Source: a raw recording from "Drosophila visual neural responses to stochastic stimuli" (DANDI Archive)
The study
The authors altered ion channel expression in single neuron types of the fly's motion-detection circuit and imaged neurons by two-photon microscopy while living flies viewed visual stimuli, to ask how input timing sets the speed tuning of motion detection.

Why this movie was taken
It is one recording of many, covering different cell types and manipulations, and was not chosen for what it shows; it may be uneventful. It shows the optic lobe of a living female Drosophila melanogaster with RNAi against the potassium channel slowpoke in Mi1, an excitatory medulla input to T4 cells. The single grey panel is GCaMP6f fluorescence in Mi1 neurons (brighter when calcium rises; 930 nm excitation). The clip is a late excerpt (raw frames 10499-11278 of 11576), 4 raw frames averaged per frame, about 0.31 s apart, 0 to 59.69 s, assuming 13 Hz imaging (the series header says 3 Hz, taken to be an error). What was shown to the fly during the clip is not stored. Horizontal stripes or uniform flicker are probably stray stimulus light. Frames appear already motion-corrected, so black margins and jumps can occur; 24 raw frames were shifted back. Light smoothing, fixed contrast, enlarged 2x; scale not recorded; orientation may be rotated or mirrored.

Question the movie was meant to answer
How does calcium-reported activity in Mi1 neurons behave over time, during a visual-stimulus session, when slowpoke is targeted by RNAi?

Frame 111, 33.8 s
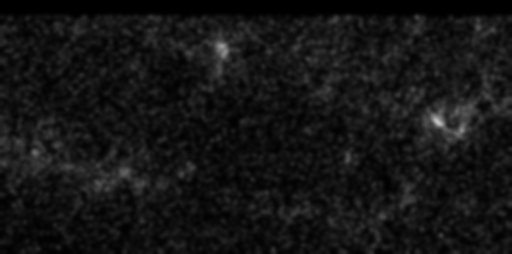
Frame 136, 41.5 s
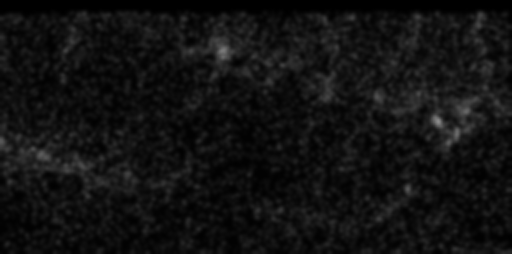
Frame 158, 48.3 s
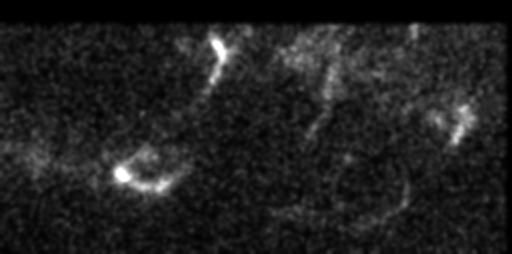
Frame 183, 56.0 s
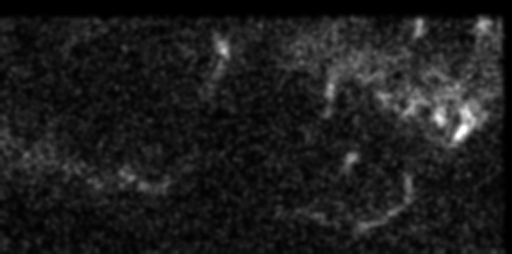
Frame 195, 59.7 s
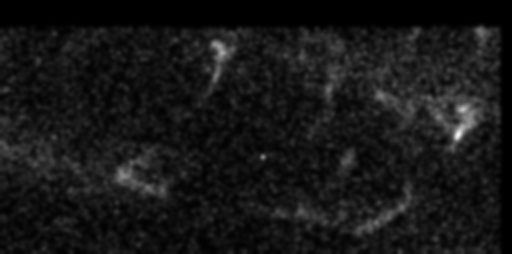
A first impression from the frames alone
Mi1 flares sweep across the field three times while stray light stays near its low level. Seen: near 37.5, 48.5 and 55.5 s, Mi1 groups flare in order (branched arbor to compact varicosity once, then the reverse twice). The tissue background, which stepped strongly at 24 and 26.2 s, rises only slightly. Inference: a bright edge that leaves the screen lit behind it should raise stray light, so a narrow bar, a dim stimulus or an intrinsic travelling event must be considered. Reduced BK current could in principle favour intrinsic events, but nothing here tests that. The earlier moving-edge explanation is therefore less secure than it sounds.

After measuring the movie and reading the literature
A bar of light probably drives the sweeps
Three sweeps of activity across one fly's visual neurons are real, and faint stray light in cell-free tissue replays the first pass backwards during the second, just as most cells reverse their order, so a bright object moving across the screen very probably caused those two and perhaps the third.

Three tests that would settle this could not be run: there is no stimulus log, no screen-off recording and no control genotype with the same stimulus. What follows is therefore a cause inferred from one movie.

Mi1 neurons report brightening in single retinotopic columns of the medulla (established knowledge), so an object crossing the visual field should light them in order. The first reader saw three ordered flares and asked whether the neurons might make them on their own.

The flares are real: 13 of 15 regions exceed 5 robust SD in all three. The arbor leads in the first sweep; the varicosity and top-left process peak before it in the other two. Among six separate sites, 14 of 15 pairs reverse between sweeps 1 and 2; agreement of 2 with 3 is weaker, 11 of 15. Registration or omitting background subtraction barely changes this. The arbor also brightens outside its flares, so this is a lag, not a clean wave.

The stray-light claim is partly wrong. Light in cell-free tissue doubles in passes 1 and 2, though that is only 11-12% of the lit-screen level; in pass 3 it is 5.5% during the flares. Its shape matters more. Pass 2 is pass 1 played backwards (r 0.97; best forward 0.85; 0 of 5000 surrogates as high), and this survives removing the flare frames (0.968). Light mirrors about frame sum 282 and the flares about 282.5, in 14 of 15 regions within 0.75 frame. Light and neurons reverse together, which an intrinsic event does not predict.

Against this reading, pass 3 is truncated and its light fits both directions equally (0.88, 0.86), so its cause is argued by analogy only. Several light humps carry no sweep, and whole-trace correlations of single cells favoured no mirror.

The best account, as inference, is a bright bar or similar limited object moved one way and then back. Light returned to its floor after both complete passes, so the reader's doubt about an edge that leaves the screen lit was fair. A wider panned pattern remains possible. Averaging limits timing to 0.31 s but cannot create opposite orders.

Five other movies sample other parts of the session and test nothing here. The source paper could not be opened. Local ON receptive fields in Mi1 (PMC13211874) and stimulus bleed-through in Mi1 imaging (PMC6823504) are in print. I conclude that this is probably ordinary retinotopic visual drive, and that nothing here bears on slowpoke.

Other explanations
1. Intrinsic travelling event, about 4% for sweeps 1-2, more open for sweep 3. For: no log; BK loss could raise excitability. Against: diffuse light outside the flares carries the same mirror (r 0.968 with flares out).
2. An edge that leaves the screen lit, about 5%. For: ordered ON responses. Against: light returns to floor after 2 of 2 complete passes. Pass 3 cannot be tested (45 units and falling when the clip ends).
3. A wider pattern panned both ways, about 15%. For: two light humps per pass and extra arbor bumps. Against: in most regions one dominant flare per pass. Not excluded.
4. Motion, focus or display artefact, about 3%. For: the black margin grows and 22 of 110 late frames hold at least one clipped pixel. Against: residual in-plane drift is only 0.8 by 2.2 px by smoothed registration, and registering leaves the order unchanged. Focus was not measured.
5. Background is mainly scattered GCaMP light, low. For: the gain map is above 1 near cells and was uninterpretable in flare frames (block medians -1.8 to 4.7). Against: away from cells in the hump windows most blocks are near 1, humps occur without flares, and the mirror survives without flare frames.
6. Chance mirror: 0 of 5000 surrogates, but these are linear and 12 lags were searched.
PROCESSING: averaging four frames blurs timing to 0.31 s, half or less of each sweep, and could hide fine order; it cannot by itself create opposite orders. There is no projection (single plane). The excerpt cuts pass 3 and omits any earlier repeats.

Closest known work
Nearest in biology: PMC13211874 (opened, passages): GCaMP6f in Mi1 brightens at light onset, with spatiotemporal receptive fields from noise bars. Same: cell, indicator, local ON responses. Differs: C2 silencing, no slo RNAi, no two-way sweep in the passages read.
Nearest in method: PMC6823504 (opened, passages): Mi1 two-photon imaging at about 13 Hz, panoramic screen, mild stimulus bleed-through subtracted. Differs: ArcLight and iGluSnFR, full-field flicker.
PMC8371135 (opened, passages): GCaMP6f receptive fields from horizontal and vertical bars in Tm1, Tm2, Tm4, Tm9 and CT1. Differs: other cells.
PMC3088675 (opening only): retinotopic columns of the optic lobe.
A search for spontaneous travelling activity in the adult optic lobe found no match.
Left as new: only that this one slo-RNAi recording shows it, with stray light as a stand-in stimulus record. No opened passage shows an Mi1 two-way sweep, but it follows from local ON receptive fields.

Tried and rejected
Forward repetition of the light profile: best r 0.85, worse than reversal. 
Whole-trace mirror correlation of single cells went against a clear mirror: forward shifts did better in 10 of 15 regions, since each trace has one main peak; only peak times were used. 
Matching pass 3's light to pass 1: no preferred direction. 
Matching other6's dim phase: failed. 
Flare-frame gain map: uninterpretable. In the 162-176 window two blocks by the left arc had gain 0.18-0.32 because those cells were fading. 
12 s epochs: kept as a hint only.
Corrected on checking: peak range is 74-490, not 100-490 units; the clipping count is 22 of 110 frames, not 22 isolated instances.

